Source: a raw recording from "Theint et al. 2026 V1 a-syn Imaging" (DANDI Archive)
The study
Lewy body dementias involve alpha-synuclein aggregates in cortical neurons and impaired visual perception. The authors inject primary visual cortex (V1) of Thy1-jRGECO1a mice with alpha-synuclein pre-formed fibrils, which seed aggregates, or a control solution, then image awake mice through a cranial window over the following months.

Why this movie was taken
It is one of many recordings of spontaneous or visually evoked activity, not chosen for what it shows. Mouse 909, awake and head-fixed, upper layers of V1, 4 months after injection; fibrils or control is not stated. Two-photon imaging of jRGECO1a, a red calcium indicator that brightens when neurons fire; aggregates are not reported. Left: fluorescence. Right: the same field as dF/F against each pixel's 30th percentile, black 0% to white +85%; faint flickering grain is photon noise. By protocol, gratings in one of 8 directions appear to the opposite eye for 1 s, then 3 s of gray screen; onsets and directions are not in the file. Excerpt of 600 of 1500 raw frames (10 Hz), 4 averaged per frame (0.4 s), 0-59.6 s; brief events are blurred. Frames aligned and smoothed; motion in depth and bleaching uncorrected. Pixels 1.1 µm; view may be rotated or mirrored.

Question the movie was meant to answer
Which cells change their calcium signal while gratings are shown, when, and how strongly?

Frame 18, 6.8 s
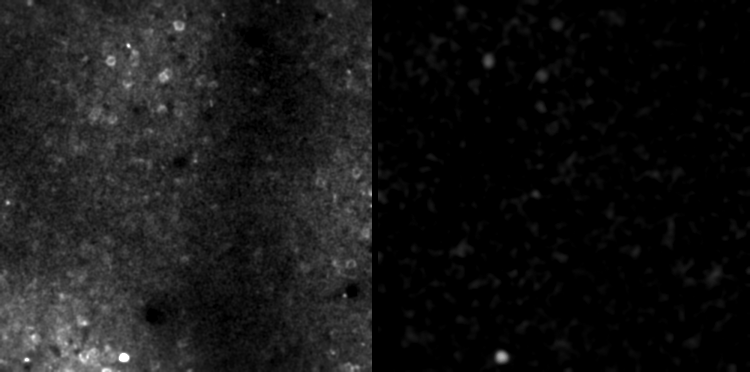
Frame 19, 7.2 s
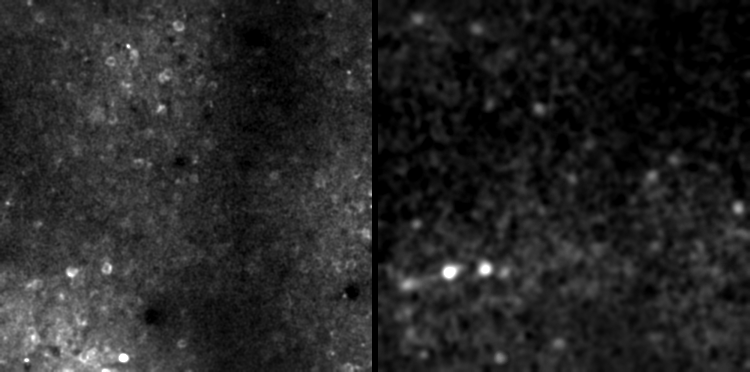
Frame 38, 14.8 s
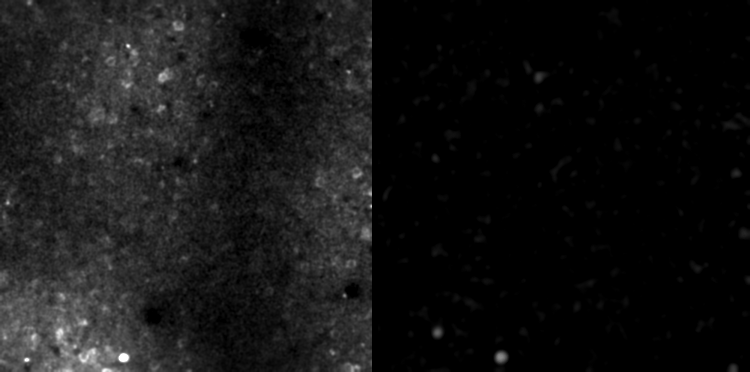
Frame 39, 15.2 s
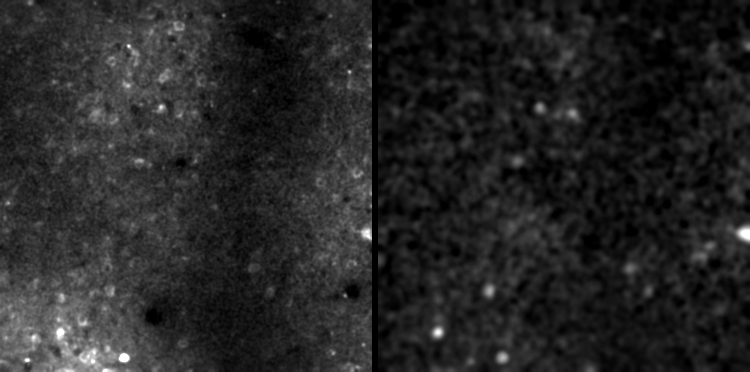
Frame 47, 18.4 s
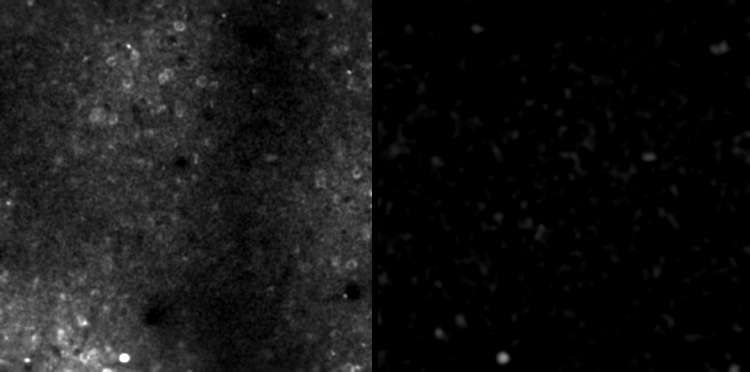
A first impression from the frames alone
One neuron fires in every one of 15 cycles, always as the rest of the population falls silent. Seen: this soma begins a rise of about 1 s every 4.0 s, to within about a frame, from 1.2 to 57.2 s, just as other somata and neuropil collapse (17.2, 29.2, 37.2 s). Most other cells join only one to a few cycles. Known: many mouse V1 pyramidal cells are direction selective, and the protocol uses 8 directions. Inference: if directions vary between trials, this cell responds at almost every direction, in the opposite phase to its neighbours. It could be an untuned offset or delayed cell, a cell released from suppression when the others stop, or the real onset responder if the others are active during gray. Its weaker events (41.2, 49.2 s) may carry the remaining tuning. The notes establish the timing; the apparent lack of direction dependence is the part that merits follow-up.

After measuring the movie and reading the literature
One neuron fires in all fifteen stimulus cycles
In this recording one cell at the edge of the picture lights up for about one second at the same moment in all 15 four-second cycles, but without the stimulus log we cannot be sure whether it answers the grating itself or a later moment after the grating has gone.

What cannot be settled comes first. The stimulus log is missing, so neither the onset nor the direction of any grating is known. Direction decoding gave no clear phase here, and two forms of an onset test disagree.

The firing itself is secure. A ring-shaped soma cut by the lower edge brightens in 15 of 15 four-second cycles. It is flat at 0.8 s, at full height (about 87% dF/F) at 1.2 s and near baseline by about 2.8 s. It is the only one of 552 ROIs above noise in every cycle. Motion is under 0.2 px, the event image is a ring, and the touching soma fires strongly only in cycle 13. Projection is not involved (single plane), and averaging cannot create a locked event, but it limits timing to 0.4 s. The 60 s excerpt limits the count to 15, the field edge removes part of the cell, and white clipping understates the tallest events.

'Always as the rest falls silent' is too strong. Field signal is lower in 14 of 15 cycles, marginally in three, and the trough comes about 1.2 s after the cell starts. After background subtraction only 30 of 301 ROIs fall significantly, and 19 rise.

I favour, at about 55%, a broadly responsive grating-onset cell. Cell-specific steps concentrate where it fires (5 up and 15 down of 301, above shuffle). They repeat between odd and even cycles there (r 0.44), as at the grating phase of mouse 271 (0.45), which direction-like recurrence marks independently. The event also lasts about as long as the grating.

Several measurements go the other way. Without background subtraction, upward steps appear 2 s away, where the field rises (16 of 301), resembling the apparent onsets of both other grating movies. The subtracted test misses mouse 598's apparent onset. Only one of the five upward ROIs is strong. Other cells' strong onsets number 107 at the field rise and 27 at this phase. A delayed post-offset cell therefore stays at about 30%, and an OFF cell to a longer grating at about 8%.

Cells responding on most cycles occur in 2 of 2 other grating movies, but in phase with their field; locked cells occur in 0 of 3 spontaneous movies. Direction independence is untested, and amplitude varies at least 3.4-fold.

The nearest opened paper, PMC13496207, already describes opposite-signed activated and inhibited populations under repeated gratings; untuned V1 cells are known too (PMC5955581). What remains new is one cell in one recording with its cause unassigned. The preprint could not be opened.

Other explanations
1. Delayed post-offset cell, about 30%: gratings at bin 8, so the cell fires about 2 s after onset and 1 s after offset. For: field rise, peak of other cells' onsets (107 at bin 8), raw upward steps at bin 8 as at the apparent onset in both other grating movies. Against: cell-specific steps and their split-half repeat concentrate at bin 3; a jitter-free 1 s delay is unusual (inference).

2. OFF cell if the grating really lasted 2 s, about 8%: the field is high for 5 bins and 15 of 301 ROIs step down at bin 3. Against: stated 1 s protocol.

3. Release when neighbours stop, under 4%: the cell starts about 1.2 s before the trough and fires while the field is still high in cycles 1-2.

4. Internal timing or expectation, under 3%: would need jittered intervals; not testable here.

5. Motion, bleed-through, display or averaging artefact, under 2%: ring image, sub-0.2 px shifts, independent neighbour. A monitor light leak could not be tested well because vessel lumens are clipped at black, but it would not be confined to one soma.

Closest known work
NEAREST: PMC13496207 (opened). Passive repeated audiovisual gratings divide visual-area L2/3 cells into stimulus-activated and stimulus-inhibited classes; 17-43% of excitatory visual-area cells inhibited by paradigm. Same: opposite-signed classes under repetition. Differs: area PM, 0.2 s audiovisual stimuli, GCaMP8f. Left as new: one V1 cell active in 15 of 15 cycles while field signal declines, cause unassigned.

PMC5955581 (opened): many V1 L2/3 excitatory cells unmodulated by grating direction; no opposite population sign.

PMC6181368 (opened): Thy1-jRGECO1a V1 cells show tuned grating responses, half-decay 110-180 ms; mostly projection neurons, which makes an interneuron unlikely here.

PMC4537103 (opened): late V1 reactivation after brief flashes; relevant to the delayed rival, but not evident in LFP above 200 ms flashes.

PMC10849505 (opened): temporally specific activity in gray periods; differs in multi-day sequence training.

PMC6098074 (opened): calretinin cells less orientation selective.

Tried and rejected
Direction decoding: worked in mouse 271 (lag 8), no clear phase here. An uncentred version favoured bins 3-4 but lost this once the untuned mean was removed; not used as evidence.

Step test without background subtraction: reverses the phase preference; reported as counter-evidence.

Step test in mouse 598: no edge found, so the test is not reliable in every movie.

Amplitude recurrence: lag 8 r = 0.40 over 7 pairs, too few, and clipping compresses the tallest events.

Raw-frame alignment: bin 3 falls at 1-4 modulo 40 here and 3-6 in mouse 271, but mouse 598 does not fit; not relied on.

Light leak through vessel lumens: uninformative, pixels at display floor.

My earlier wording that most neighbours quieten: withdrawn; only 30 of 301 ROIs are significantly lower.

